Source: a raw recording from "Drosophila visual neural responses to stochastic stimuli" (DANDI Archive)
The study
The authors image motion-detection neurons in the optic lobe of living fruit flies during visual stimulation, and alter ion channel expression in single cell types to ask how the timing of their signals affects the speed tuning of motion detection.

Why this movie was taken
It is one of many recordings, apparently a genetic control: a female whose label (T4T5_GC6f_CacRNAi) indicates the cac RNAi transgene with no target cell type. Direction-selective T4 (light edges) and T5 (dark edges) neurons carry GCaMP6f, brighter when calcium rises. Two-photon imaging, 930 nm. Left: fluorescence, fixed contrast. Right: change from each pixel's 25th percentile in this clip (dF/F, -39.6% black to +630.9% white, dim pixels damped). The clip covers 0 to 59.69 s, the first 780 of 12762 raw frames, 4 averaged per frame (about 0.31 s, taking 13 Hz as correct; a series header says 3 Hz). Stimulus type and times are not stored; horizontal stripes or uniform flicker are probably stray stimulus light. Frames appear already motion-corrected, so black margins and jumps can occur; 19 raw frames were moved back. Lightly smoothed. No scale; view may be rotated or mirrored. Not chosen for its content; may be uneventful.

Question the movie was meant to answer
How does calcium in T4 and T5 neurons behave during a visual-stimulus session in this control fly, where and when does it change, if at all?

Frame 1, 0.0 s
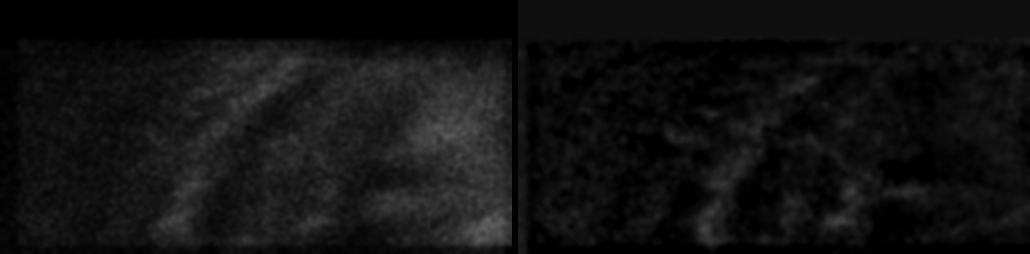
T4 and T5 neurons are the fly's first strongly direction-selective motion cells. T4 dendrites in the medulla's layer 10 compare light-edge signals from neighbouring points of the eye, and T5 dendrites in the lobula do the same for dark edges. Both send axons to the lobula plate, where four layers each receive cells preferring one of four directions (PMC5582866). From other work, depolarisation by well-timed inputs opens voltage-gated calcium channels, and GCaMP6f reports the calcium that enters. Cacophony (cac) encodes the pore subunit of one such channel, whose calcium drives transmitter release at presynaptic sites (PMC7655108). Knocking it down in an input cell could alter signal timing and hence speed tuning. This fly appears to carry the RNAi without a cell type to express it, so its channels should be intact and its responses should serve as the reference.

At the start, the T4/T5 arbors are quiet. Resting GCaMP6f outlines an oblique strip of neuropil with a fainter fringe on its outer side, and beyond a dark gap a broader region of arbors. These are probably different T4/T5 arbor layers, though I cannot assign them from this view. The weak patches along the strip are no response: the tissue is displaced in this first moment, which pairs bright edges with dark ones. No visual response is evident.

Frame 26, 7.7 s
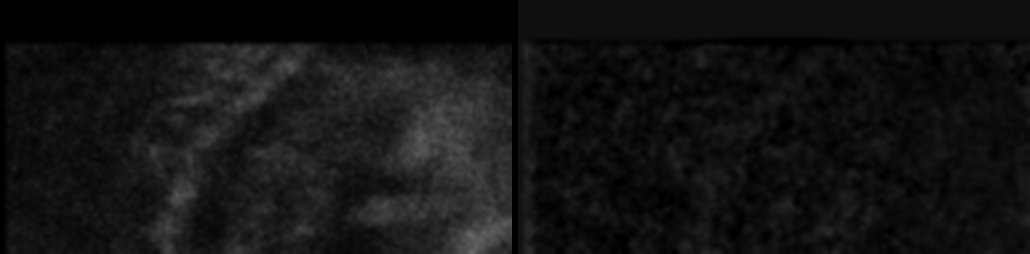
T4 and T5 stay at rest through this interval. From about 1 s to 7.7 s their calcium remains near baseline in both the oblique strip and the broader region beside it, with only grainy fluctuation in dF/F and no layer or patch rising above it. The arbors remain visible because GCaMP6f gives some fluorescence at resting calcium, so that brightness does not mean activity.

In other work, these cells respond little to a static or uniform scene, because their dendrites need correctly ordered inputs from neighbouring points to depolarise strongly. The faint diffuse light over the whole field, probably stray light from the stimulus screen, is low and steady too, so the fly is probably viewing a dark, unchanging screen. A stimulus outside these cells' receptive fields or directions, if too dim to leak, would look the same. The silence says nothing about cac.

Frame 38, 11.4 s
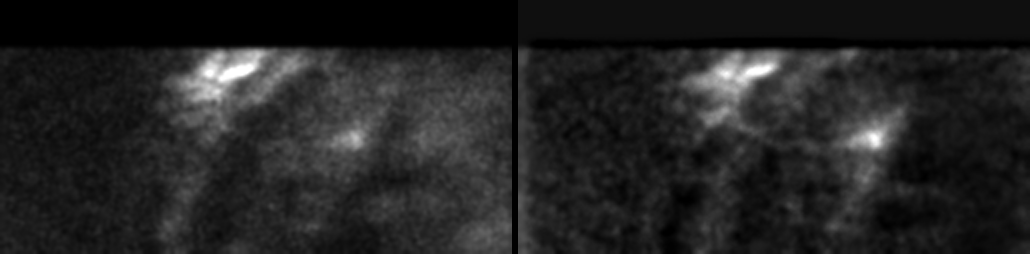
T4/T5 activity now appears as brief, local calcium rises, and it starts as the stimulus screen seems to light up. From 8.0 s the diffuse light over the whole field, probably stray stimulus light, begins to climb; it has about doubled by 10 s. At the same moment cells at the lower end of the oblique strip brighten, peak near 8.6 s and fade almost to rest by about 10 s. A second, far stronger rise begins at the upper end, faintly at 10.5 s and clearly by 10.8 s. By 11.4 s it fills several neighbouring patches on the strip's outer side and is joined by a compact focus in the broader region across the gap, with a faint thin line between the two.

These arbors are retinotopic, so separate patches probably report motion at different points in the visual field. A screen that brightens gradually would fit a light edge moving across it, the stimulus that drives T4. The paired sites could be the dendrites and axon terminals of the same cells, with the line a connecting neurite, but this view cannot prove it. The decay fits calcium clearance plus GCaMP6f kinetics after input ends.

The tissue also shifts from 10.8 s, so weaker streaks beside dark bands may be displacement; the intense foci are too bright for that alone.

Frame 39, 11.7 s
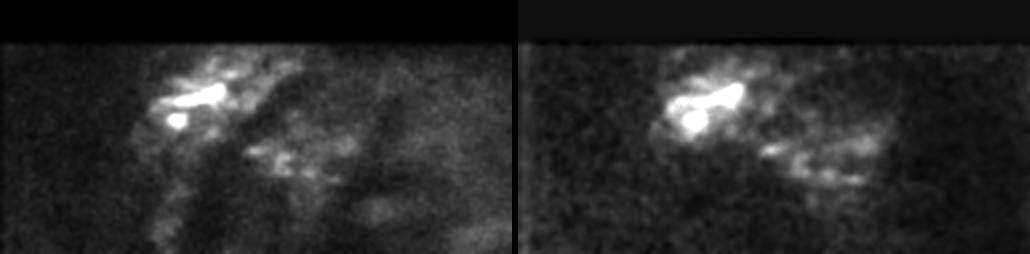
T4/T5 activity strengthens sharply and recruits more sites within about 0.3 s. The separate patches give way to a long, intense band with a compact round focus beside it, both at the top of the dF/F scale. They lie mainly in the outer fringe of the upper strip, with a weaker share in the part of the strip next to the gap. Across the gap, the single focus is replaced by several small spots in a row, reaching back toward the strip, while the lower strip stays near baseline. Such a fast rise probably reflects strong depolarisation opening calcium channels in a small group of neighbouring columns.

Activity on both sides of the gap again fits dendrites and axon terminals of the same cells, with the small spots perhaps being terminals or neurite swellings, but a shared stimulus to different cells would look similar.

The resting arbors have realigned since 11.4 s and the paired dark bands are gone, so the apparent shift of the hot spots between columns may be partly tissue movement; the brightening itself is not. Its local extent argues against stray stimulus light.

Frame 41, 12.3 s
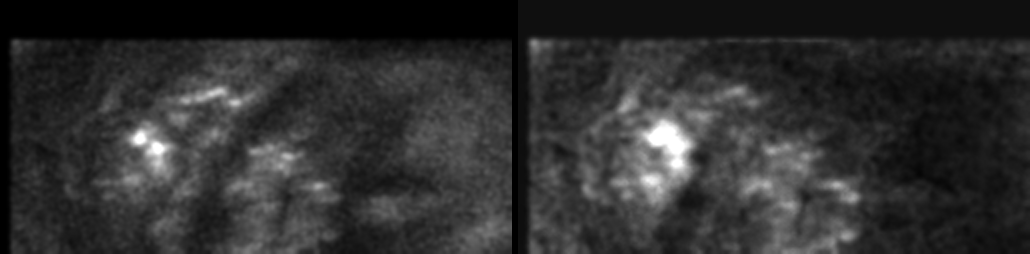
T4/T5 activity now travels along the retinotopic map. At 12.0 s the upper band and round focus are still bright but waning, while cells further down in the strip's outer fringe, near baseline at 11.7 s, ignite as two intense foci. By 12.3 s the upper band has fallen to a thin, moderate remnant, the new foci persist, and weaker calcium rises appear below them. Across the gap, activity also spreads downward, from the row of spots into lower patches.

This parallel, ordered recruitment favours a moving edge or bar crossing successive columns over isolated flashes, with dendrites and axon terminals probably both reporting it. The diffuse screen light keeps rising meanwhile, which suits a light edge. The upper band's fall within about 0.6 s fits input ending, then calcium clearance and GCaMP6f decay.

A thin process beside the upper strip brightens at 12.0 s, perhaps a neurite carrying calcium toward a cell body. The tissue is displaced slightly at 12.3 s, so this may contribute to the fading and the faint new patches, but hardly to the strong foci.

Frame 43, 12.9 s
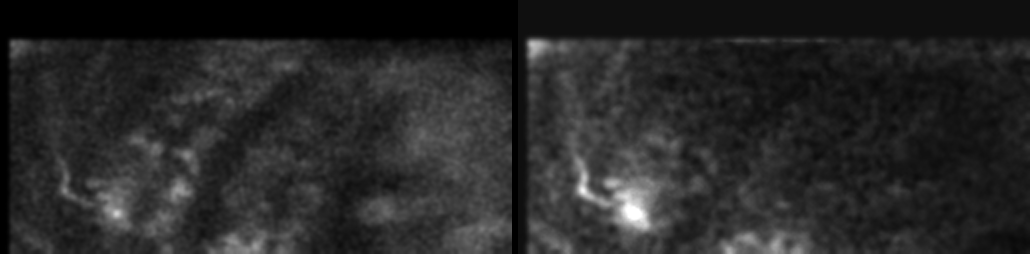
The wave of T4/T5 activity reaches the lower part of the retinotopic map and leaves recovering columns behind it. By 12.6 s the two intense foci have dropped to modest levels and a new focus peaks near the lower end, again in the fringe outside the strip rather than in the strip beside the gap, which shows only modest spots. Across the gap, the rows active at 12.3 s fade while calcium rises sharply at the lower edge of the field. The upper-to-lower sweep, from about 10.8 to 12.9 s, has taken just under 2 s at an even pace, with both regions advancing together, which strengthens the case for a moving edge or bar. By 12.9 s the lower focus is still strong but alone on its side, and the partner patches across the gap are weakening.

A thin, bent process running into the new focus also lights up by 12.6 s and stays bright. Because the earlier process lay beside columns active then, each active cell probably carries calcium into its own neurite, perhaps the fibre toward its cell body or axon. Whether this is spread of depolarisation or calcium diffusion cannot be told here.

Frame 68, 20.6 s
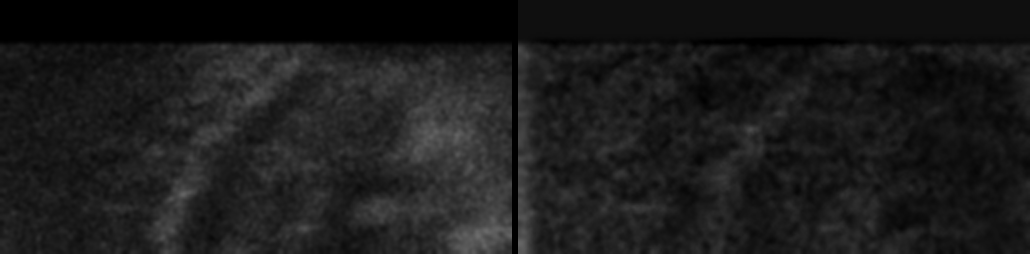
T4 and T5 return to rest and stay there, although the stimulus screen is probably still lit. By 14.2 s the intense lower focus, its bent neurite and the partner patches across the gap have all fallen to near baseline, the focus losing more than half its signal by 13.5 s. No new columns follow them. The diffuse light over the field, however, stays at nearly twice its level before 8 s. The cells therefore ignore steady brightness and need motion, as direction-selective cells should.

This ending fits synaptic drive stopping once the light edge left the imaged receptive fields and the screen stood still behind it, with pumps and exchangers then clearing calcium; GCaMP6f unbinding probably sets part of the decay. Brief displacements, for example at 14.2 and 15.7 s, do not explain the silence, because the strip's resting texture returns between them. The neurite is now indistinguishable from background, so it was visible mainly because of its calcium.

At 20.6 s a faint rise lines the middle of the strip, with a weak streak beside its lower part. This could be early activity, but the strip's outline has also changed, so a focal shift is as likely.

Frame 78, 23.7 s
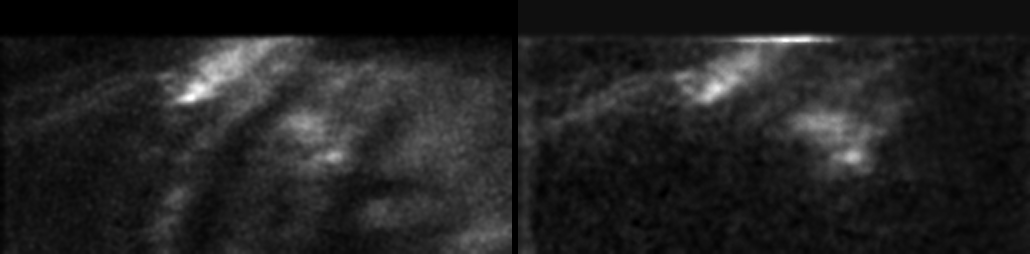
A second bout of T4/T5 activity begins, again at the upper end of the retinotopic map, and this time as the screen seems to darken. The diffuse light that had stayed high starts to fall at about 22 s. By 23.4 to 23.7 s calcium is high in a band along the outer side of the upper strip and in a cluster across the gap, while lower columns stay near baseline. The strong rise takes at most about 0.6 s, as before, and paired sites again fit dendrites and axon terminals driven together. The falling light suggests a dark edge entering these receptive fields, which would drive T5 rather than T4. No sweep is visible yet.

A thin fibre leading away from the upper strip brightens first, faintly at 21.5 s and clearly by 22.8 s. Its active arbor may lie just outside the field or focal plane, with stimulation then reaching the imaged columns. The lower strip brightens modestly and briefly around 22.2 s; a passive landmark sharpens then too, so a small focal change may explain part of both.

The streaks beside dark bands at 23.1 s are tissue displacement, and the thin line at the image margin is an edge effect. The faint mid-strip rise at 20.6 s vanished by 21.2 s, so it was probably not the start of a response.

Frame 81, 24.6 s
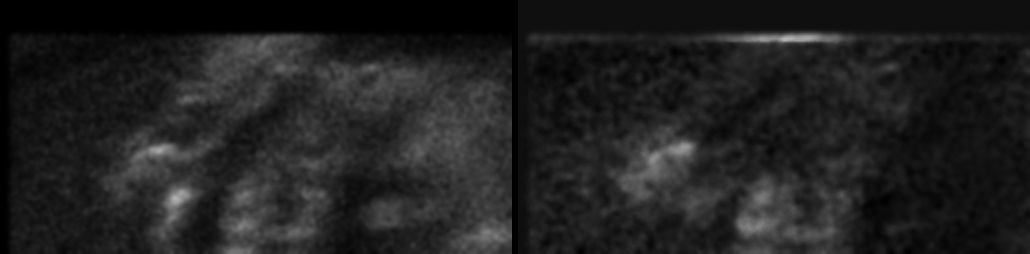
The second bout becomes a sweep down the retinotopic map, in the same direction as the first. At 24.0 s T4/T5 calcium retreats from the upper band to its lower tip, and by 24.3 s that band is near rest while a compact, hooked focus ignites further down the strip's outer side. Across the gap, activity steps down in parallel, from the upper cluster to two lower patches and then toward the lower field edge. By 24.6 s the hooked focus is dimmer and more spread out, and the lower strip brightens modestly.

Corresponding stages follow the first sweep by about 12 s at similar speed, which suggests a repeated moving edge or bar rather than spontaneous activity. The resting landmarks stay largely in place, so tissue movement cannot explain this sequence.

The thin fibre fades along with the upper band, so it probably belongs to those columns' cells, although an arbor just out of view remains possible.

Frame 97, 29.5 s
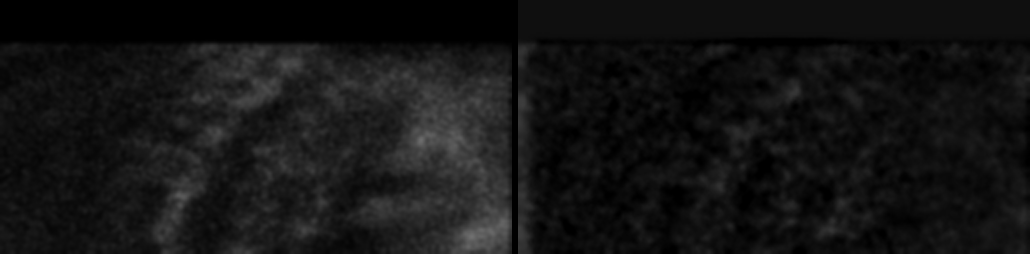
The second sweep reaches the lowest imaged columns, then T4/T5 calcium returns to rest. At 24.9 s the hooked focus has broken up into scattered activity lower down, the lower strip beside the gap brightens strongly, and intense foci light the lower field edge across the gap, as strongly as at the same stage of the first sweep. By 25.5 s both sites have weakened and the hooked focus has almost gone. This order completes a sweep that crossed the imaged map in just under 2 s, the same pace as the first.

A weak tail follows: modest calcium in the lower strip and in the patches across the gap declines through 26.2 and 27.1 s and is near baseline by 28.0 s. It lasts longer than the end of the first sweep. Weak continuing input could keep calcium slightly raised, or the focal plane may now catch different branches. The diffuse light falls over the same time to its original low level by about 29 s, as expected if a dark edge has finished crossing the screen and left it dark. The parallel fading on both sides of the gap again suggests shared drive.

The compact spot in the upper fringe at 26.8 s, and the lower-strip spot and thin oblique line at 28.6 s, appear with tissue displacement, so I do not count them as responses. The cells are quiet at 29.5 s.

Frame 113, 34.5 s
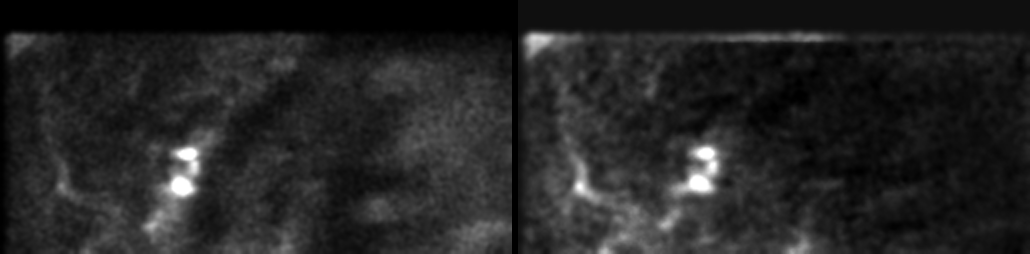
A third bout of T4/T5 activity begins, this time at the lower end of the map and in the strip beside the gap, as the diffuse light starts to climb again at about 32 s. The patch at 31.1 s is tissue displacement. From 32.3 s fine processes and a faint patch brighten in the outer fringe, and by 33.5 s a hooked patch and a bent fibre beyond it carry clear calcium; the faint fringe activity seems to drift downward. Strong activity follows in the other direction: the lower strip and the lower field edge across the gap rise by 33.8 s, the lower strip is intense by 34.2 s, and at 34.5 s the brightest foci sit in the mid-strip, while the upper strip stays near rest.

The returning light suggests a second light edge, and the new starting point suggests it comes from the opposite side. The earlier sweeps ran mainly in the fringe, whereas the strong foci now hug the gap, so different arbors are probably active, although a small focal shift could contribute.

Across the gap, calcium stays weaker than in the strip and is confined to the lower edge. The fibre brightens before the strong foci and extends toward the lower strip. It probably belongs to active T4/T5 cells, perhaps as a cell-body fibre. A bright patch at the field corner could be a cell body, but an edge effect is possible there.

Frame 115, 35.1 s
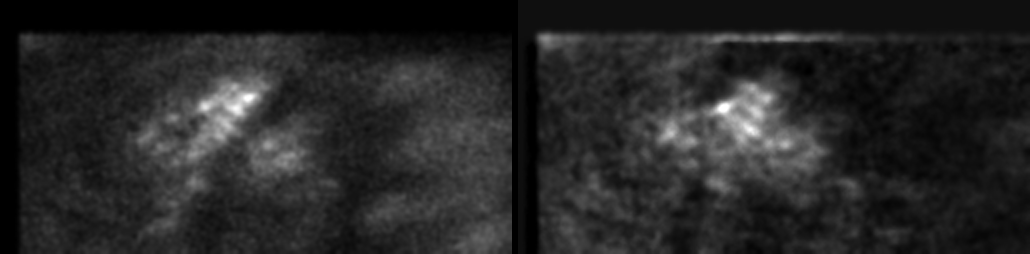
The third bout is a sweep up the retinotopic map, opposite to the first two. The T4/T5 foci that were intense in the mid-strip at 34.5 s weaken by 34.8 s as calcium rises in columns just above them. By 35.1 s a broad, patchy group in the upper strip is active and the lower strip is near rest. A cluster just across the gap and a weaker patch in the outer fringe rise in parallel.

A light edge moving the other way would explain this. In other work, opposite directions drive different T4/T5 subtypes, whose axons end in different lobula plate layers (PMC5582866). The movie now shows such a split: the downward sweeps were strongest in the outer fringe, while this one is strongest in the strip beside the gap. The fringe and the strip are therefore probably two neighbouring lobula plate layers holding axon terminals of cells with opposite preferences, since dendrites of the subtypes share their layers. That would make the region across the gap the likelier site of dendrites, but the layers cannot be named here.

The foci dim very quickly for GCaMP6f, and the tissue shifts, so displacement probably adds to their loss. The bent fibre fades along with the lower columns, supporting its link to those cells.

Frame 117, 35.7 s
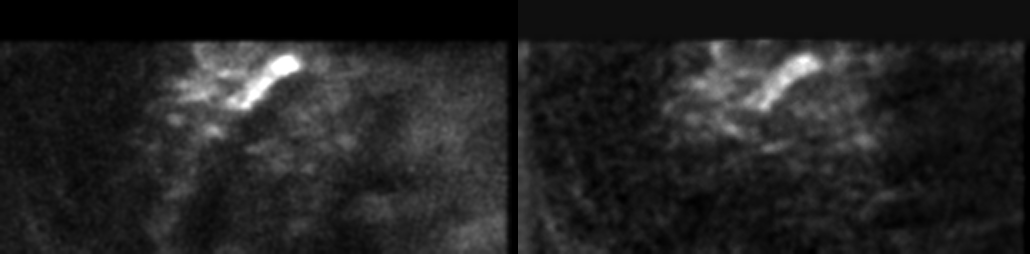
The third bout nears the upper end of the retinotopic map. At 35.4 s T4/T5 calcium is spread across the upper strip and its outer fringe. By 35.7 s it is concentrated in one intense, continuous band at the strip's top, right beside the gap, while the columns just below fall to modest levels and the lower strip stays near rest. The climb from the lower end has taken a little over 1.5 s, and its pace, just under 2 s for the whole imaged map, matches that of both downward sweeps. An edge moving the opposite way at the same speed remains the best explanation.

Across the gap, the compact cluster gives way to weaker, scattered spots rather than a matching bright patch. The partner arbors of these cells may lie outside the plane, or may respond less strongly to this edge, and the spots may be arbors still clearing calcium. The tissue is also displaced by a few micrometres at most, so the band's sharp shape and some of the fading could partly reflect movement.

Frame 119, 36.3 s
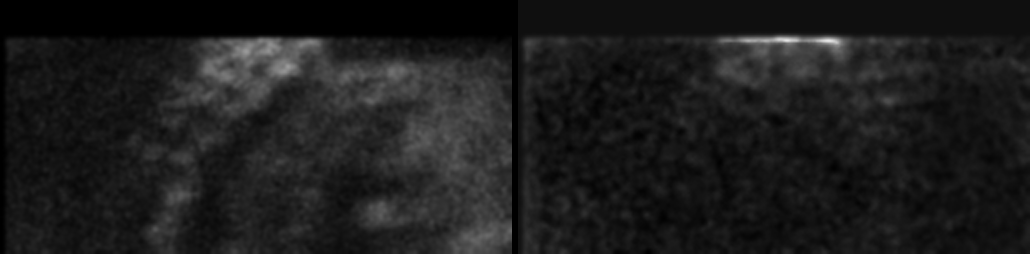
The third bout ends as the last T4/T5 columns, at the top of the retinotopic map, return toward rest. At 36.0 s the upper band is still bright, at roughly four fifths of its level 0.3 s earlier, with a second, weaker band in the outer fringe. The real fall comes next: by 36.3 s the band has lost about half its brightness and only a weak rise remains in both. The lower columns stay silent, and across the gap the scattered spots fade, leaving little above baseline.

The moving edge has probably passed beyond these cells' receptive fields, so synaptic drive stops and calcium is cleared. Activity may continue in columns above the imaged field, but the bright line along the upper margin is an edge effect and no evidence for that.

The band keeps its shape and place while dimming, which supports real calcium decay, although small tissue shifts continue and may change how fast it seems to fall.

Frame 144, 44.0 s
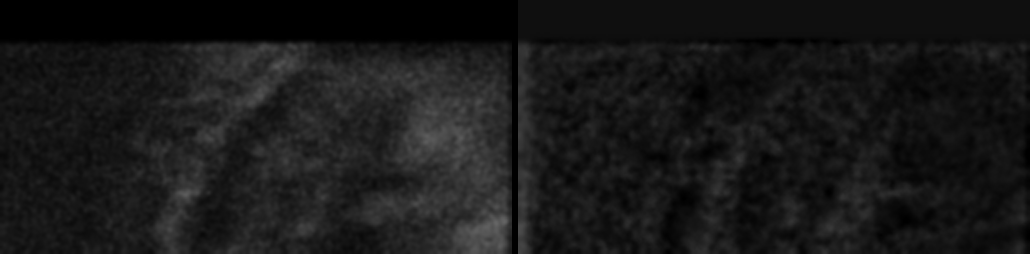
T4 and T5 return to rest and stay there, again on what is probably a lit screen. By 37.5 s the last weak calcium in the upper band and on the strip's outer side is gone, and at 40.0 to 42.8 s both the strip and the region across the gap are near baseline, with their resting texture intact. The third bout therefore ended cleanly, within about 2 s of its intense peak, and no new sweep has begun by 44.0 s. The diffuse stray light meanwhile stays well above its level at 28 to 32 s, as it did after the first sweep. The light edge has probably crossed and stopped, and the cells ignore the steady brightness it leaves.

The bright spot at the lower strip at 38.8 s sits beside dark bands while the whole tissue is displaced, so it is not a response. The weak streaks at 44.0 s likewise accompany a shift of the strip.

A faint curved fibre outside the lower strip at 37.5 s, clearest near 37.8 s, appears while nearby columns are silent. It is probably a neurite brought into focus, so focal shifts may also have contributed to the bent fibre's earlier visibility.

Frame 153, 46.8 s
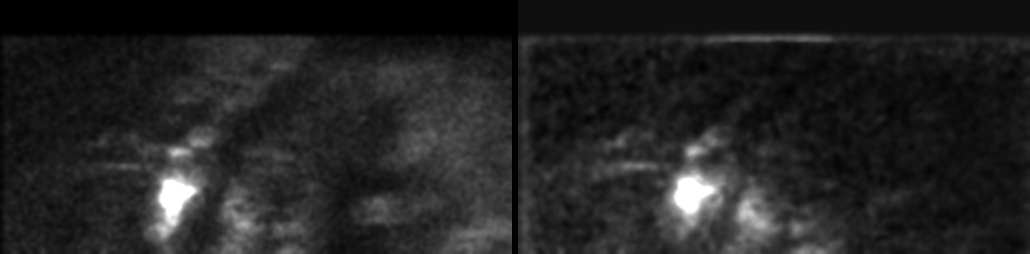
A fourth bout of T4/T5 activity begins at the lower end of the retinotopic map, after the cells stay quiet to 45.8 s; the weak patches at 44.9 s accompany tissue displacement. At 46.2 s calcium rises modestly near the strip's lower end. By 46.5 s it is intense a little higher, and by 46.8 s the peak has climbed further, with weaker patches just above it, while the upper columns remain at rest. Three steps in the same direction mark the start of an upward sweep, about 12 to 13 s after the third. The activity lies in the strip beside the gap, with little in the outer fringe, which suits the same preferred direction and lobula plate layer as in the third bout.

Across the gap, a cluster brightens at the matching level, more clearly than at the third bout's onset. It probably belongs to partner arbors of the same cells, perhaps their dendrites.

Thin processes on the strip's outer side light up too, probably neurites sharing the calcium rise. The resting strip has changed somewhat, so focus may shape the weaker patches, but the main focus is far too bright for that.

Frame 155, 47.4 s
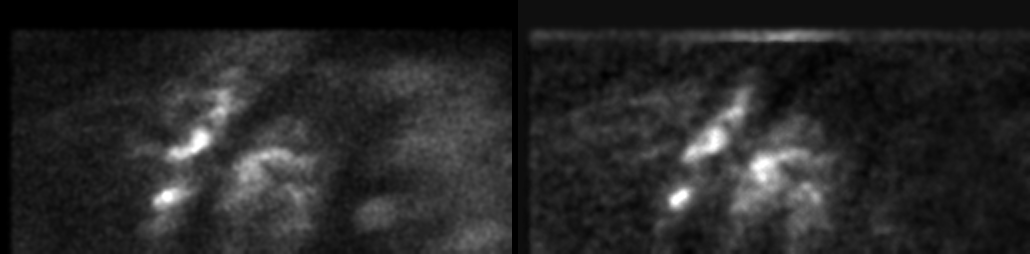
The fourth bout continues as an upward sweep along the retinotopic map. At 47.1 s the T4/T5 columns just above the first focus, only weakly active at 46.8 s, reach intense calcium while that focus is still bright. By 47.4 s activity extends into a narrow band toward the upper strip, and the first focus has shrunk to a compact spot. The same direction, place beside the gap and pace as the third bout make a repeated edge the best explanation.

Across the gap, calcium climbs in parallel and strengthens into a curved band with a second patch farther from the strip. Relative to the strip, this region responds more strongly than in the third bout. If the strip holds axon terminals of one lobula plate layer, these may be the dendrites of the same cells, but that is a guess.

The thin outer process fades by 47.1 s as its neighbouring focus weakens, and fainter fibres appear higher up at 47.4 s. Small changes of the imaged plane probably sharpen the spot and affect these fibres.

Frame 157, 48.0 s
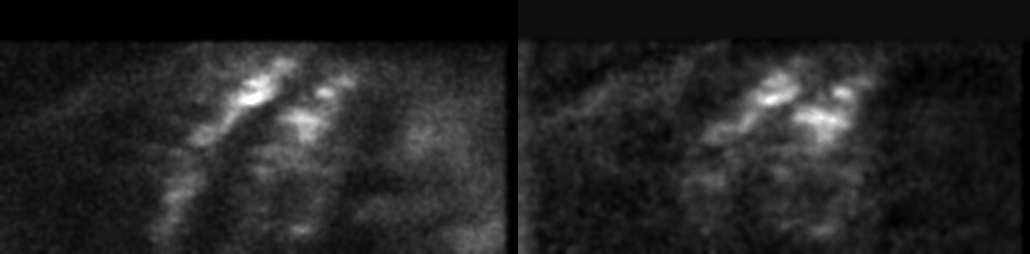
The fourth upward sweep reaches the upper retinotopic map, with both T4/T5 regions climbing together. By 47.7 s, calcium has spread broadly through the upper strip while the compact lower spot dims. By 48.0 s, it peaks in an intense focus near the strip's top, with a weaker tail below and the lower strip close to rest. The climb from the 46.8 s focus takes about 1.2 s, matching the third bout, which strengthens the case for an edge repeating the same movement.

Across the gap, a new cluster ignites above the curved band by 47.7 s as that band fades, and stays strong at 48.0 s with a small focus above it. This handover fits arbors of successive columns. The partner signal was weaker in the third bout, which could reflect the imaged plane, or an edge of the other polarity driving T4 in one bout and T5 in the other.

A long, faint fibre leads away from the upper strip, as in the second bout, so it may belong to upper-column cells, though focus also affects its visibility. Small tissue displacements continue, so the foci's exact shapes are uncertain.

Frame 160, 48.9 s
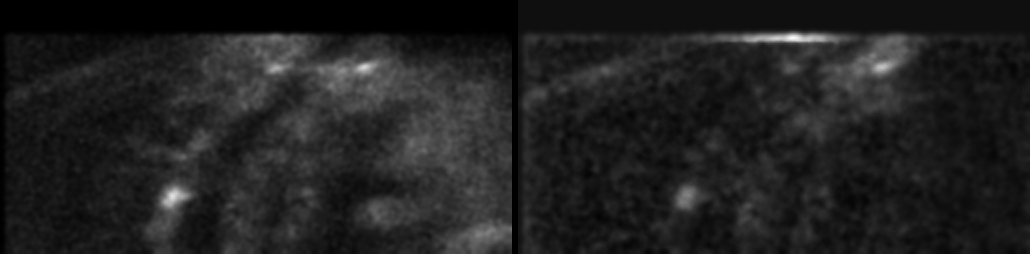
The fourth sweep leaves through the top of the retinotopic map, and the T4/T5 columns behind it recover. At 48.3 s calcium in the upper strip moves to a new compact focus above the earlier one. By 48.6 s that focus is weakening, and by 48.9 s it is only slightly above rest. Across the gap, the cluster active at 48.0 s dims while calcium spreads upward into a second patch, then peaks at 48.6 s in a small spot still higher, which remains visible at 48.9 s.

The partner signal outlasts the strip by at least 0.3 s. These arbors may lag or clear calcium more slowly than those in the strip, or they may belong to columns above the imaged field. The bright line along the upper margin is an edge effect and cannot settle this.

A focus brightens modestly in the lower strip at 48.9 s, without an equally clear partner. It could be new activity, but the tissue is displaced and a compact structure already sat there at rest, so focus is as likely. The long fibre remains faintly visible.

